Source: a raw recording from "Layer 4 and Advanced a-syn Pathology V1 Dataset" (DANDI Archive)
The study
Alpha-synuclein preformed fibrils, which seed Lewy-like aggregates, were injected into mouse primary visual cortex (V1), and neuronal calcium was imaged there in vivo, in layer 4 at 3-6 months and in Thy1-jRGECO1a mice at an advanced stage (11-13 months).

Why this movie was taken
It is one of many recordings collected to follow neuronal activity. It shows live Thy1-jRGECO1a mouse 1127 in a spontaneous run, 13 months after injection; the file does not say whether this mouse got fibrils or was a control. Two-photon imaging of jRGECO1a, a red calcium indicator in excitatory neurons, brighter when they fire; it does not label aggregates. Left: fluorescence, fixed contrast. Right: dF/F in the same field against each pixel's 30th percentile in this clip, 0% (black) to +26% (white); fine speckle is noise and embossed edges are tissue motion. 150 frames, 0.4 s apart, 0-59.6 s, an excerpt (raw frames 1454-2053 of 3000, 10 Hz). Four raw frames are averaged per frame, with smoothing in time and space, so brief events are blurred. Frames were rigidly aligned (largest shift 5 px). Spatial scale is not recorded; the view may be rotated or mirrored.

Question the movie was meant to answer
What spontaneous calcium activity do V1 excitatory neurons show at this late stage, where in the field, and when?

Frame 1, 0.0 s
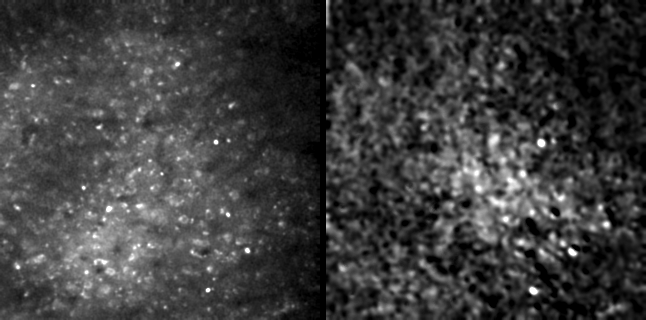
The excitatory neurons of this aged V1 carry jRGECO1a, which brightens when spikes open voltage-gated channels and calcium enters the cell, then dims over hundreds of milliseconds as pumps and buffers clear it. Ring-like profiles are probably somata with indicator in the cytoplasm and little in the nucleus. The haze between them is neuropil, the intermingled dendrites and axons whose summed signal reports local population activity. Dark gaps are probably vessels or unlabelled cells. With no stimulus given, recurrent, thalamic and arousal-related inputs drive the firing. The experiment asks whether that activity is sparse, synchronous or patchy at this late stage; this mouse may be a control, and aggregates would be invisible here.

As the clip opens, a broad patch of neuropil near the middle of the field sits modestly above its baseline, with brighter cell-sized spots within it, which suggests shared activity among neighbouring processes rather than one neuron firing alone. Focus drift could also contribute, since paired bright and dark edges beside this patch show that the tissue is displaced. The brightest compact bodies are also bright in raw fluorescence; in jRGECO1a tissue such spots are often lysosomal indicator or, with age, lipofuscin, so their apparent rises are not yet evidence of spiking.

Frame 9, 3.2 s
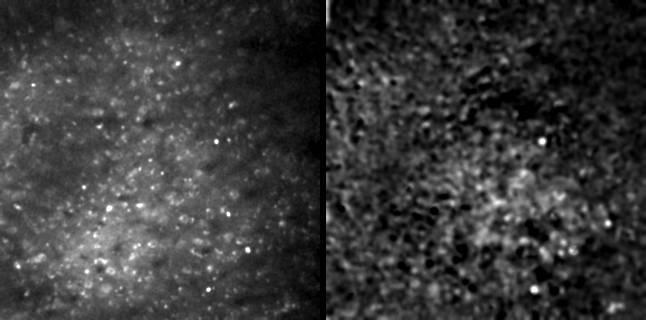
The shared neuropil signal fades slowly over these three seconds, and no soma shows a clear rise and decay of its own. The upper part of the central patch sinks toward baseline first, while its lower part stays modestly raised. A single burst of spikes would normally clear from jRGECO1a within about a second, so the slow fade suggests either gradually declining input to many dendrites and axons or tissue slowly changing depth.

The second explanation gains weight here: by 2.8 s, tissue just above the patch has dropped below its baseline, and one compact body near the patch loses most of its apparent rise between 2.0 and 2.8 s while remaining bright in raw fluorescence. Movement probably explains that loss better than calcium clearance. Another compact body stays elevated throughout, unlike a brief spike-evoked transient, which further supports a non-spiking source such as lysosomal indicator or lipofuscin.

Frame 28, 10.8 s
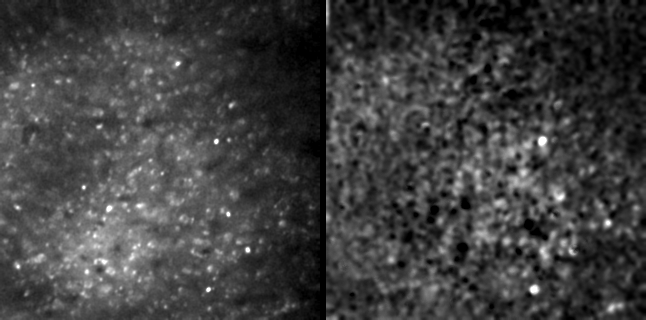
The neuropil stops fading and then lifts by about 2-3% across much of the field, while no excitatory neuron shows a convincing spike-evoked transient. The lift reaches the lower tissue by about 9.2 s and the side away from the compact bodies by 10.8 s; the central patch, already raised, gains little. Shared input during a change in arousal could do this. A slow change in imaging depth could too, because compact bodies in the lower tissue brighten with the haze at first.

Movement clearly contributes. Puncta soften briefly near 6.8 s and recover within about a second. At 9.6 s the compact bodies lose part of their apparent rise together while the cell-sized dark spots nearly vanish, and by 10.8 s both have returned. Separate bodies and their surroundings changing in step fits tissue briefly passing near its usual position better than coordinated calcium entry and clearance. One cell-sized spot beside the patch is brighter at 10.8 s, but it was already partly visible as a shifting crescent, so it remains only a candidate for firing.

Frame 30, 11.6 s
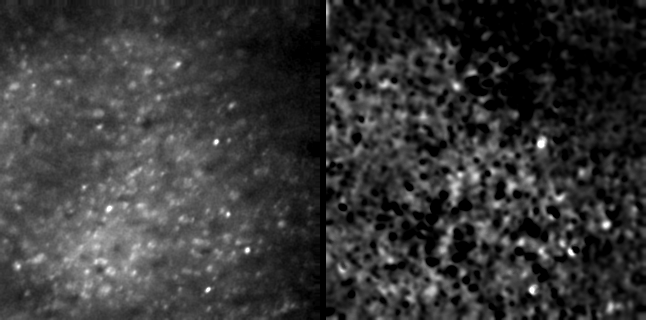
The cortex most likely shifts in depth over these 0.8 s, so the loss of signal is not good evidence that neurons fall silent. Neuropil above the central patch drops below baseline by 11.2 s and further by 11.6 s, while cell-sized dark spots multiply across much of the field. In raw fluorescence many small puncta dim or blur together, including the compact body near the top, yet the broad haze persists. Calcium clearance would dim active cells without blurring inert-looking bodies; tissue leaving the focal plane does both. Vessel dilation could absorb light regionally, but would not readily explain the softening. A body movement by the mouse is a plausible cause, though behaviour is not shown.

The spot that appears beside the darkened region is flanked by dark cell-sized profiles, so it is probably a structure entering focus. The earlier firing candidate beside the patch thins back to a crescent, which weakens the case for spiking. The central neuropil remains modestly raised, but any real activity there cannot be separated from this movement.

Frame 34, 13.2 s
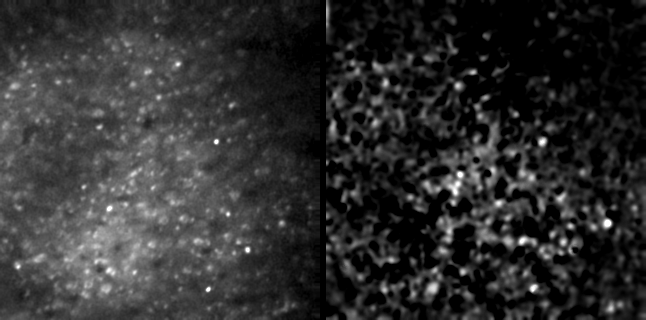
The neuropil now loses its shared signal across most of the field while the tissue is still out of place, so the decline cannot be read simply as falling input. Haze changes little until 12.0 s. By 12.4 s the puncta regain some contrast, but their arrangement does not return to its usual pattern; it departs further and is most altered near 13.2 s, as if a different depth had come partly into focus. Over the same second the neuropil sinks by about 2-3%, clearly beside the lower central patch, while the region above stays dark. Reduced synaptic drive with calcium clearance could contribute. So could the changed depth, or dilating vessels absorbing light.

Three neighbouring spots in the central patch brighten together by 12.4 s and stay bright. They were already faintly raised, and they strengthen as the new depth comes into view, so they are more likely structures entering focus than neurons firing together. A beaded dendrite or adjacent somata with sustained calcium remains possible, but no clear decay has followed.

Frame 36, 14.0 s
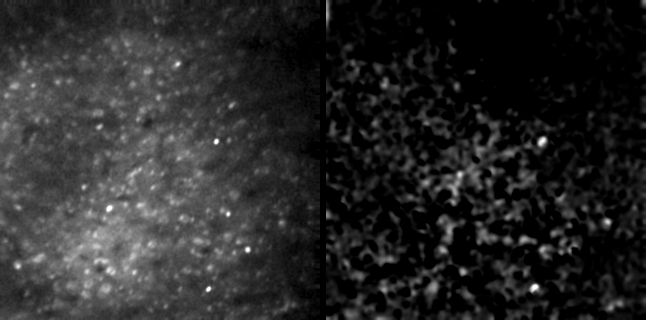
The neuropil signal keeps sinking across the whole field in two similar steps, leaving the central patch only faintly above baseline and the region above it almost uniformly below. Falling input to many dendrites and axons, with calcium clearing as firing declines, could produce this pace. However, small puncta also soften or dim again in raw fluorescence by 14.0 s, so a renewed depth shift probably contributes. Vessel dilation is another possibility: in awake cortex, blood volume often rises a second or two after movement or arousal, absorbing light and displacing tissue, but no vessel visibly widens here.

The three neighbouring spots now fade, supplying the decay missing earlier. Because they fade along with surrounding neuropil and other puncta, this still does not identify them as firing neurons. Two compact bodies remain bright while another, nearer the field edge, dims sharply; that mismatch fits uneven defocus of largely calcium-insensitive bodies. No soma shows a separate transient.

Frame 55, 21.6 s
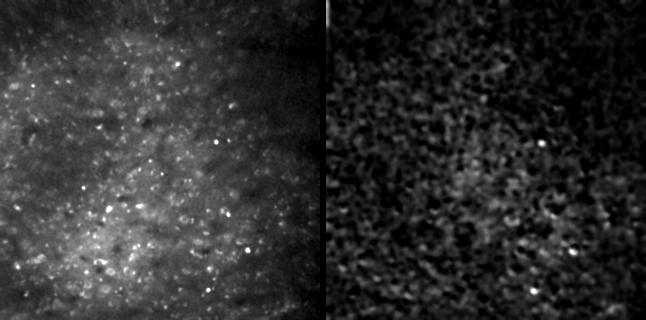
The cortex settles back into focus first, and the tissue above the central patch regains its brightness several seconds later, probably as less light is absorbed there rather than as firing returns. Puncta are sharp and back in their usual arrangement by 15.2 s, yet that region's haze is still about 6% dimmer than it will be at 20 s. Its compact bodies are also about 9% dimmer, whereas bodies in the lower tissue are nearly at full strength. Haze and bodies recover together by about 20 s. Calcium clearance would dim active neuropil without equally dimming inert-looking bodies; a dilated vessel overhead would dim both. In V1 neurons carrying a calcium-independent label, fluorescence also falls when vessels dilate [PMC12119086]. A residual local depth or tilt offset remains possible, and no vessel is seen widening here.

Outside that region the neuropil settles some 3-5% below its level before the disturbance and does not regain it. The central neuropil rises modestly by 20.4 s and stays up at 21.6 s, but its compact bodies brighten too, so shared input need not explain it. Beside it, a few ring-like profiles, probably somata, emerge with dark edges nearby, which displacement explains better than spiking. No soma shows a distinct transient.

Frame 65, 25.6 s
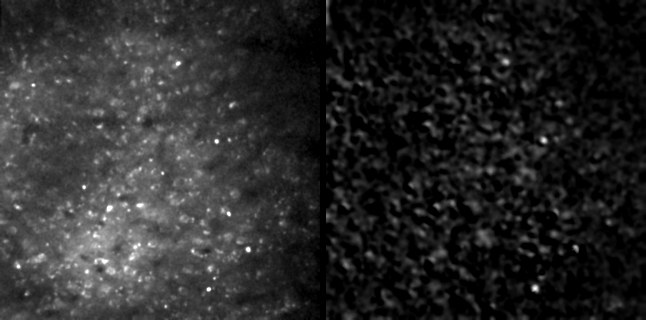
The cortex shifts sideways again, and one soma-sized patch below the central neuropil stands out afterwards, but it is not a good case of a neuron firing. The patch is indistinct at 23.6 s, clear at 24.4 and 24.8 s, and weaker by 25.6 s. However, the same place was already raised above its surroundings earlier in the clip, dips just before the shift, and then only partly recovers. When the raw fluorescence is followed with the residual displacement removed, its contrast against nearby tissue ends no higher than it was at 22 s. A diffuse soma or tuft of dendrites, dipping and then recovering with the movement, explains this better than calcium entry and clearance. A small calcium change could still be hidden.

The shift is clear: at 23.6 s edge contrast nearly vanishes and the compact bodies lose much of their apparent rise, then both return by 24.4 s with edges reversed. The earlier ring-like profiles beside the patch do not persist through this, supporting displacement over spiking. The central neuropil's modest rise fades by 25.6 s and its compact bodies dim with it, which favours the new tissue position over waning input.

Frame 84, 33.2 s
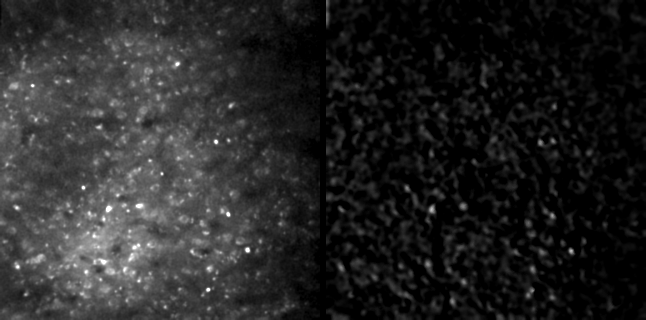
The neuropil lifts weakly and broadly, then loses that signal, but much of the change is shared by structures that should not report calcium. The haze gains about 1-2% by 29.6 s, most evenly in the central and upper tissue, and compact bodies in the central, lower and far-side tissue brighten over the same seconds. It eases by 32.0 s and falls faster by 33.2 s, when much of the upper neuropil is below baseline and the central bodies have dimmed again. Shared input waxing and waning on dendrites and axons would raise the haze alone. Brightening of both fits better with slow changes in light absorption or imaging depth, although a small calcium component could ride on them. Puncta stay sharp, so blur is not the cause.

Within the raised neuropil, a ring-like profile, probably a soma, stands out at 29.6 s beside a pair of compact bodies, shrinks to a spot by 30.8 s and is nearly lost by 33.2 s. Its raw contrast stays within its own earlier range, so this is not a clear cytoplasmic calcium transient. The neighbouring pair persists, as calcium-insensitive bodies would. The earlier soma-sized patch is still faintly visible at 28.0 s, again unlike a brief burst.

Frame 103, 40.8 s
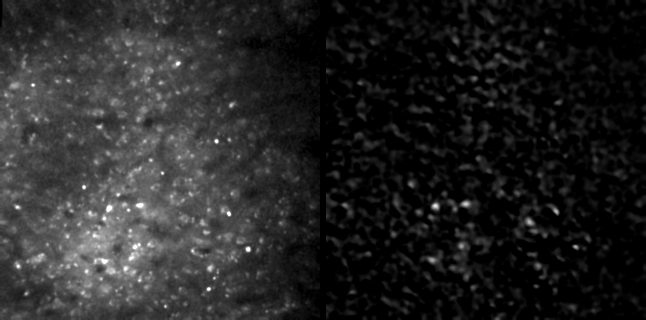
One two-lobed structure among the dim, probably somatic profiles beside the lower neuropil brightens over several seconds, but the rise is gradual and shared with nearby compact bodies, so slow drift in depth explains most of it. It is faint at 33.2 s, clear by 34.4 s, strongest at 38.4 to 39.6 s, and weaker by 40.8 s. Its contrast against surrounding tissue has been climbing since about 15 s, as has that of two compact bodies nearby, while bodies elsewhere slowly lose theirs. Repeated spiking in adjacent somata, or in a soma with a proximal dendrite, could hold calcium up this long, yet it would not move with inert-looking bodies. The small extra peak near 39 s follows a tissue shift.

That movement is certain: at 36.8 s edges across the field stretch along one diagonal while the structure shrinks, and by 40.8 s they run in another direction. The neuropil lifts slightly around 35.6 s and by 2-3% in the central tissue at 38.4 to 39.2 s, then subsides. Compact bodies within the central tissue brighten more than the haze at that moment, so shared input is not needed to explain it. There is no field-wide synchronous burst.

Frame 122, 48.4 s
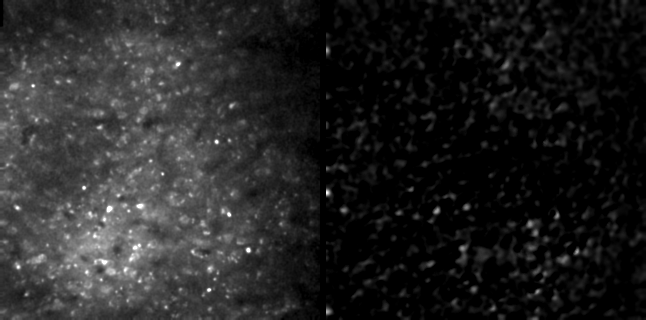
The central neuropil dims over about four seconds, losing some 3% by 45.6 s, and its compact bodies dim along with it, so the loss looks optical rather than a fall in firing. Clearance of calcium would dim the haze but spare calcium-insensitive bodies, and would be over sooner. The dimming is regional: at 44.8 s neuropil toward the top stays faintly raised while central and neighbouring tissue is below baseline. Puncta remain fairly sharp, which argues against simple blur; slow vascular absorption or a small, uneven depth change fits better. Only weak, patchy recovery follows by 48.4 s.

The two-lobed structure looks bright through 43.2 s, weak at 44.8 and 46.0 s, and raised again by 47.2 s. Its raw contrast changes little once the residual displacement is removed, and edges change direction across the field over the same period, so displacement explains most of this flicker without renewed spiking. The neighbouring pair of compact bodies fades yet stays bright in raw fluorescence, as movement would cause. A faint soma-sized patch appears below by 48.4 s, barely above its surroundings and too weak to call firing.

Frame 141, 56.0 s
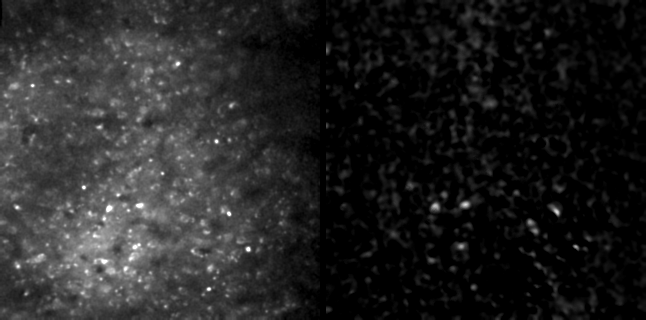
The tissue briefly leaves its plane, refocuses, and then dims above the centre for about two seconds, a small repeat of the sequence seen near 11-20 s. Puncta soften from 52.0 s, are most blurred near 52.4 s and sharpen by 53.6 s. The neuropil toward the top is lowest only afterwards, about 2% down near 54.4 s, and recovers by 56.0 s; its compact bodies dim as well. Dimming that outlasts the defocus in the same region fits vessel dilation after a body movement, or slow mechanical settling, better than neurons falling silent, though neither behaviour nor vessel width is shown.

No excitatory neuron shows a separable spike-evoked transient. During the defocus one of the neighbouring compact bodies loses its apparent rise and becomes a hollow ring, its light spreading into its surround, while the other fades to a faint smear. Both return strongly by 53.6 s. Calcium clearance would not hollow out a compact body in this way.

The two-lobed structure dims with them but stays traceable, which fits an object partly leaving focus. The faint soma-sized patch of 48.4 s does not persist, and a small diffuse spot in the upper tissue at 56.0 s is too briefly seen to call firing.

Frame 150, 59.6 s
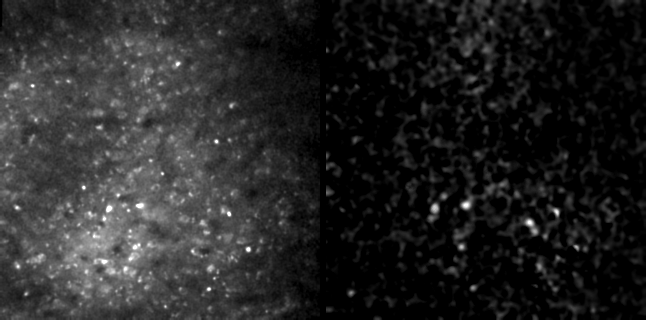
The two-lobed structure strengthens gradually again, but as part of the slow drift in depth rather than as a clear spike-evoked transient. It brightens from 56.8 s, is strong by 58.4 s and remains so at 59.6 s. One compact body nearby strengthens over the same seconds while another narrows as a crescent, so structures are entering and leaving the plane together. Its dim raw fluorescence still allows a soma or proximal dendrite, and a modest sustained calcium change cannot be excluded, because the clip ends before any decay.

The neuropil gains only a weak, patchy signal in the upper tissue and, by 59.6 s, around the compact bodies. Puncta stay sharp, and compact bodies in the upper tissue also look brighter than they did before 56 s. Relaxing absorption or changing depth could therefore explain this as well as slight shared input. The diffuse spot of 56.0 s fades to near background by 57.2 s, too faint to call firing.

Across the minute, this field shows slow regional brightness changes that compact bodies often share with the haze, with no synchronous burst and no clear somatic transient. Brief or weak firing may be hidden, and nothing here can be attributed to alpha-synuclein.

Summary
In these excitatory V1 neurons, spikes admit calcium and jRGECO1a brightens, then dims as calcium is cleared; in Thy1-jRGECO1a V1 the half-decay is only about 110-180 ms [PMC6181368]. Neuropil sums this signal across many dendrites and axons. At 0.0 s the central neuropil was raised about 11%, and it faded over a few seconds. A 2-3% lift spread across much of the field at about 9-11 s. At 11.2-14 s the tissue left its plane: puncta blurred, their pattern was most altered near 13.2 s, and the neuropil sank. Focus returned by 15.2 s, but the region above the centre stayed dim until about 20 s. Most other neuropil settled some 3-5% below its earlier level. Smaller rises followed near 20-22, 29.6 and 38.4-39.2 s, with a low central period around 44-51 s. A shorter defocus at 52.0-52.8 s was again followed by dimming above the centre, near 54 s.

A soma-sized patch stood out at 24.4-24.8 s, but that place had been raised earlier and only partly recovered from a movement-linked dip. A two-lobed structure strengthened slowly from about 15 s to the end, in step with compact bodies nearby. The compact bodies behaved as largely calcium-insensitive structures, possibly lysosomal indicator or lipofuscin.

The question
The movie answers this only partly. It shows no field-wide synchronous burst and no soma with an isolated spike-evoked transient; no local rise exceeds about 10% once drift and movement are allowed for. In a run from the same mouse a month earlier, the same measure finds many cell-sized rises of about 25-40% over their surroundings. The weak neuropil rises here are doubtful as activity: in the central tissue, compact bodies brighten and dim with the haze, whereas in that earlier run 10% neuropil rises leave compact bodies unchanged. The late part of the 9-11 s lift, just before the first large defocus, is the least contradicted candidate for shared input. Averaging could hide brief or sparse firing, so silence is not shown, and depth may differ between runs. With treatment unknown, no pathological effect can be inferred.

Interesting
1. The region above the centre stayed dim for several seconds after focus returned (15.2-20 s), its haze about 6% and its compact bodies about 9% down, and a weaker repeat followed the 52 s defocus. Blood absorbing light after a body movement is the likeliest cause; hemodynamic occlusion changes even calcium-independent fluorescence in V1 [PMC12119086]. I am confident of the lag and moderately confident that it is not calcium. Recording pupil, locomotion and vessel diameter alongside a calcium-insensitive fluorophore would test it.

2. The plane drifted slowly all minute: several compact bodies bright at 0.0 s lost roughly a quarter to a third of their contrast, others gained a similar fraction, and the two-lobed structure followed the same course. I am fairly confident that this is axial drift or tilt; bleaching may add to the overall decline. Matching frames to a z-stack would test it.

3. Many puncta are bright in raw fluorescence, and one became a hollow ring at 52.0 s, probably through defocus. Thy1-jRGECO1a accumulates in lysosomes [PMC6181368], and lysosomal autofluorescence rises with age in mouse cortex [PMC10067636]. I am moderately confident that they are not spiking somata. Emission spectra, LAMP1 staining and younger or indicator-negative mice would identify them.

